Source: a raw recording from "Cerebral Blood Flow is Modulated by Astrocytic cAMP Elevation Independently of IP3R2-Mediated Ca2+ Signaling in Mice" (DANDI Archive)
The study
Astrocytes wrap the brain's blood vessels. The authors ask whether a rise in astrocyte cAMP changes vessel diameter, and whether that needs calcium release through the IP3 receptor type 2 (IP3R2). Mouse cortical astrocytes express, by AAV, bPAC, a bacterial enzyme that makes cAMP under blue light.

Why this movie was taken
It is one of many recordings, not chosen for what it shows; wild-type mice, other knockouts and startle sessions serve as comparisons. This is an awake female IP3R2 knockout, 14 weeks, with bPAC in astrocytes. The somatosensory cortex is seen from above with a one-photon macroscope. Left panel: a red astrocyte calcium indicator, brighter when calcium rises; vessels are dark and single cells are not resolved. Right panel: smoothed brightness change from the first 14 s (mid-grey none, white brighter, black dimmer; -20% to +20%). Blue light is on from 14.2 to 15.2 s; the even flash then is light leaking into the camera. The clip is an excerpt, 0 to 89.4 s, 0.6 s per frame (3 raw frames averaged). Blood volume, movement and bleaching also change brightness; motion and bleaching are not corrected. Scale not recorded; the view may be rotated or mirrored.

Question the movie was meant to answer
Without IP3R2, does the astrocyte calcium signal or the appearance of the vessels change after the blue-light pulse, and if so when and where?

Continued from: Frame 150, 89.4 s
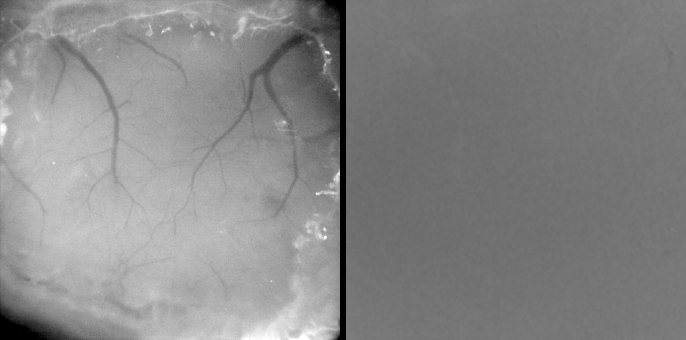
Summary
Astrocyte endfeet sheathe the cortical vessels, and bPAC should raise astrocyte cAMP under blue light, although cAMP was not measured. Without IP3R2, the astrocytes lack their main route for releasing stored calcium. Before the pulse, the pooled calcium signal swung by about 1 to 1.5% either way, and the trunks paled and darkened with it. Leaked light dominated from 14.4 to 15.0 s, and by 15.6 s the signal was almost back to rest. The cortex then brightened to about 4.6% (6% on one side) near 18 s and settled by 21.6 s. Calcium or less absorbing blood could explain this; sideways movement could not. Afterwards the signal was mostly slightly below baseline, ending about two percent low, as bleaching, more tissue blood or lower calcium could produce. The surface trunks paled briefly and repeatedly (for example at 28.8, 45.6, 63.0, 66.0 and 86.4 s). One short stretch of the unforked trunk widened from about 31 s, by 10% at 40 s and 14% near 56 s, then largely recovered by 75 s. The tissue shifted slightly at about 63 s.

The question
The movie answers partly. The clearest response to the pulse is the brightening from about 16 to 20 s, broad but strongest over one side and the lower cortex. It was about three times the baseline excursions but cannot be assigned securely to calcium. No sustained calcium rise followed up to 89.4 s. Vessel appearance changed in two ways. Both trunks paled faintly and repeatedly, but similar swings preceded the pulse. A short stretch near the thick end of the unforked trunk also dilated slowly, starting about 16 s after the pulse, while the forked trunk and the far end of the same trunk changed little. A second pulse recording from this mouse brightened more, to about 9%, but that stretch did not widen, so a link to cAMP is not shown. One wild-type recording brightened by a similar amount, about 5%, and faded more slowly. Single recordings, with no mouse lacking bPAC, cannot show what the missing IP3R2 changed.

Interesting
1. Both surface trunks pale together, irregularly and often some 4 to 10 s apart, slightly ahead of or out of step with the cortex, and without narrowing. This could be shared blood-volume swings tied to arousal, or small focus changes. Confidence in the recurrence is high, in its cause low. Labelling plasma, measuring diameter and recording pupil and movement would test it.

2. The brightening after the pulse grew once the light was off and favoured one side and lower cortex. Uneven bPAC or indicator expression, regional calcium entry or a haemodynamic change could explain it. Confidence is high in the pattern, low in calcium. Repeated pulses, mice without bPAC, a calcium-insensitive red fluorophore and an expression map would separate these.

3. One stretch of the unforked trunk dilated for about 40 s while its neighbours did not. Both margins darkened together before the tissue shifted, so displacement cannot explain it; only the one-sided dark line after 64 s is mainly displacement. Confidence is fairly high in the widening, low in its cause. It could be a locally active arterial wall or a spot where endfeet respond late to cAMP. Repeated pulses, sham pulses and two-photon imaging of that segment would decide.

